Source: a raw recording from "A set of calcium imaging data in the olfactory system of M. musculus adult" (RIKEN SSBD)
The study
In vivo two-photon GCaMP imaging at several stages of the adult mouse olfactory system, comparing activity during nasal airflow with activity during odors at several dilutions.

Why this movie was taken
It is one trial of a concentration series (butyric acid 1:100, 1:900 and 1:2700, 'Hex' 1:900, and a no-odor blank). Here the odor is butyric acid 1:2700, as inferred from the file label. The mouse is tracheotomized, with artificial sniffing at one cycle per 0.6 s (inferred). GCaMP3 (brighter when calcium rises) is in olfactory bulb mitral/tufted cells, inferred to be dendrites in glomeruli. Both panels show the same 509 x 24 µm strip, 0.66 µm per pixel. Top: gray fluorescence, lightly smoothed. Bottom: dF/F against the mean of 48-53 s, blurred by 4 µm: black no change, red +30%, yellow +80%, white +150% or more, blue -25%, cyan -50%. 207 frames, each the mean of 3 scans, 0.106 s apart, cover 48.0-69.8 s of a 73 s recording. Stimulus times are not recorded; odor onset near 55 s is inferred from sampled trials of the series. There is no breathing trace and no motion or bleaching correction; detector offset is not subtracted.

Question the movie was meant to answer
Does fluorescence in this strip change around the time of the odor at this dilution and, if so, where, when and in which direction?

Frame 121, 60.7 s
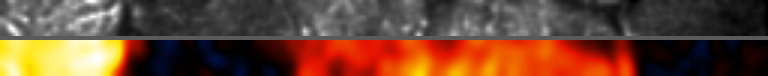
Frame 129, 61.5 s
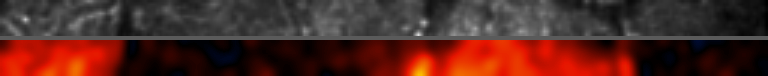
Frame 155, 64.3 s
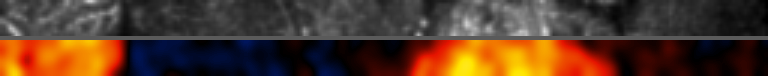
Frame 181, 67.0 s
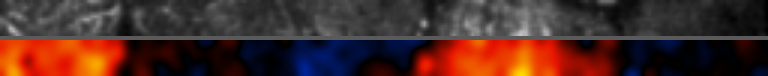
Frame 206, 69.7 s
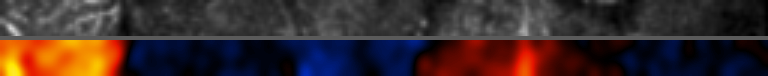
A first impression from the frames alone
The after-response becomes stronger than the late odor response. Seen: this compartment runs down from about 130% to sniff swings of 45-65% by 60.7 s and bottoms near 26% at 61.7 s. It then rebuilds sniff by sniff to peaks of 65-72%, which last until 69.2 s. Inference: simple odor washout should give a shrinking response. Growth after offset suggests that during odor the territory was held down by adaptation at a too-high concentration or by inhibition from other active glomeruli, and was released when the odor fell. The sister trials, in which this region responds least at the highest concentration, fit that reading.

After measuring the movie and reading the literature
Activity dips, then rebuilds after weak odor ends
In one trial of five, after a weak butyric acid puff ended, one patch of the mouse smell center dipped for about a second and then rebuilt to about its late-odor level, not securely above it, with bigger swings at each artificial sniff.

The missing tests come first: no repeat of 1:2700, no odor or airflow trace and no sensory-terminal recording exist, so cause is untested. The claim that the after-response becomes stronger than the late odor response is not secure. In the core, late odor is 100% and after-odor 104%, while the same comparison slid along the blank reaches 13 points. Flanks and edges are weaker after odor.

What is seen, in one trial of five, is a dip and rebuild. The compartment runs down from 230% to 92% during odor, dips to 76%, returns to about 103% and stays near there until 69 s. The core gain of 25 points exceeds the blank maximum of 14. Position is stable to a quarter pixel and neighbouring patches stay flat or fall, so drift or focus did not make it. The sniff swing nearly doubles, 15 to 27%, mostly through lower troughs. No other movie shows the rebuild: gains are -2, -4, -34 and -6 for 1:900, 1:100, Hex and blank.

The sister trials divide the interpretation. Response falls with dose in three of three butyric trials (230, 120, 6%), as the first reader said. But release from too strong an odor should be largest at the two strong doses, and neither grows afterwards. The right patch rises after odor in four of four odor trials, but the blank rises by a similar amount two seconds later, so it helps little. Lingering butyric acid, seen by a territory that prefers weak odor, is my leading inference at about 40%: a left compartment stays active afterwards in three of three butyric trials and in neither Hex nor blank. Its similar size across a 27-fold dose range speaks against simple residue, and its apparent dip and rebuild did not survive the blank test. Release stands at about 25%; the rest is shared by returning odor, another input and chance fluctuation.

One feature is less ordinary. In the left compartment the peak moves by about half a sniff cycle after odor in three of three butyric trials, while a neighbour keeps its timing. In the finding's own compartment this is clear in one of three, and may be only a return to pre-odor timing.

On/off output glomeruli (PMC8474650) and glomeruli weakened by strong odor (PMC11908152) are in print. The record holds no text on this, and the source figures were not seen. Repeats with an airflow trace and a photoionization detector would decide.

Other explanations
1. Release from adaptation or inhibition when odor falls (first reader), about 25%. Against: no core growth at 1:900 or 1:100 (0 of 2), where release should be greatest; Hex ends in an undershoot; after exceeds late by only 4 points. For: inverse dose trend, run-down during odor. The right patch rises 12-25% just after offset in 4 of 4 odor trials, but the blank rises by a similar 14 points about 2 s later, so this support is weak. Not excluded: desensitization or residue could hide release at strong doses.
2. Odor returning after 62 s (valve purge then residue), about 10%. Against: left falls after about 65 s while core is flat. Untested without a detector.
3. A different off-driven input at another sniff phase, about 10%. For: the left peak moves by about half a cycle in 3 of 3 butyric trials, also without a sinusoid fit, and neighbour N does not. Against: in the core this is clear in 1 of 3, slow in 1:900, absent in 1:100; in the main trial the core merely returns to its pre-odor peak bin (2, 5 in odor, 2 after).
4. Motion, focus, bleaching, saturation or spill, under 5% for the dip and rebuild.
5. Single-trial fluctuation during odor, about 10%: the blank null is for a resting glomerulus, and slow fluctuation may be larger when fluorescence is doubled. Needs repeats of 1:2700, none available.

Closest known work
Nearest opened: PMC8474650 (passages read): two-photon output glomeruli; 28/500 measurements have both on and off responses. Same: M/T glomerular on and after-odor activity. Left as new: a rebuild over about 3 s in 1 trial, and the sniff-timing change in the left compartment (3 of 3 trials); neither was in the passages seen.
PMC11908152 (passages read): M/T glomeruli weakened by stronger odor, explained by interglomerular inhibition. Same: inverse dose trend. Differs: responses during odor.
PMC4219419 (passages read): occasional mitral off-responses, none in almost 1000 external tufted-odor pairs.
PMC6397952 (passages read): some M/T cells respond to two-fold concentration decrements within single sniffs.
PMC3578271 (passages read): juxtaglomerular OFF cells.
PMC3610170 (passages read): offset responses produced by sniff changes in awake mice; sniffing here is artificial (inferred).
PMC8059884 (passages read): diverse glutamate dynamics, slow return after offset.
Not openable: PMC3761593 (odor afterimage), PMC6666444 (peripheral adaptation at high concentration).

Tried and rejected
Went against my first reading: fixed windows put the left rebuild within blank drift in 3 of 3; the core's after-minus-late gain within it too; blank right patch rises 14 points late.
Missing and not runnable: repeat trials of 1:2700, concentration, airflow, sensory terminals, GABA block.
Could processing make it? Averaging 3 scans (0.106 s) leaves about 5.7 frames per sniff, enough for the sniff cycle but coarse in phase (about 0.18 cycle per frame); the left and core shifts are larger. The 24 um strip sees one plane, so the swing could mix several dendrite types. dF/F normalization and undone gamma alter sizes, not the order dip then rebuild; detector offset was not subtracted. The excerpt ends at 69.8 s, so the decay of the after-response is unseen.
Motion and focus: <=0.25 px. Neurite removed: dip and rebuild remain. Positive control: Hex gives 227% in the same compartment, blank none. The collapse at 69.5-69.8 s (core 124 to 13, left to 126) looks like a missed or ended sniff but cannot be settled. Baseline image correlation to the main movie in this compartment is 0.93, 0.70, 0.81, 0.57 (1:900, 1:100, Hex, blank), so dose comparison is approximate. Core baseline phase differs between trials (about 0.05 butyric, 0.4-0.6 Hex and blank).

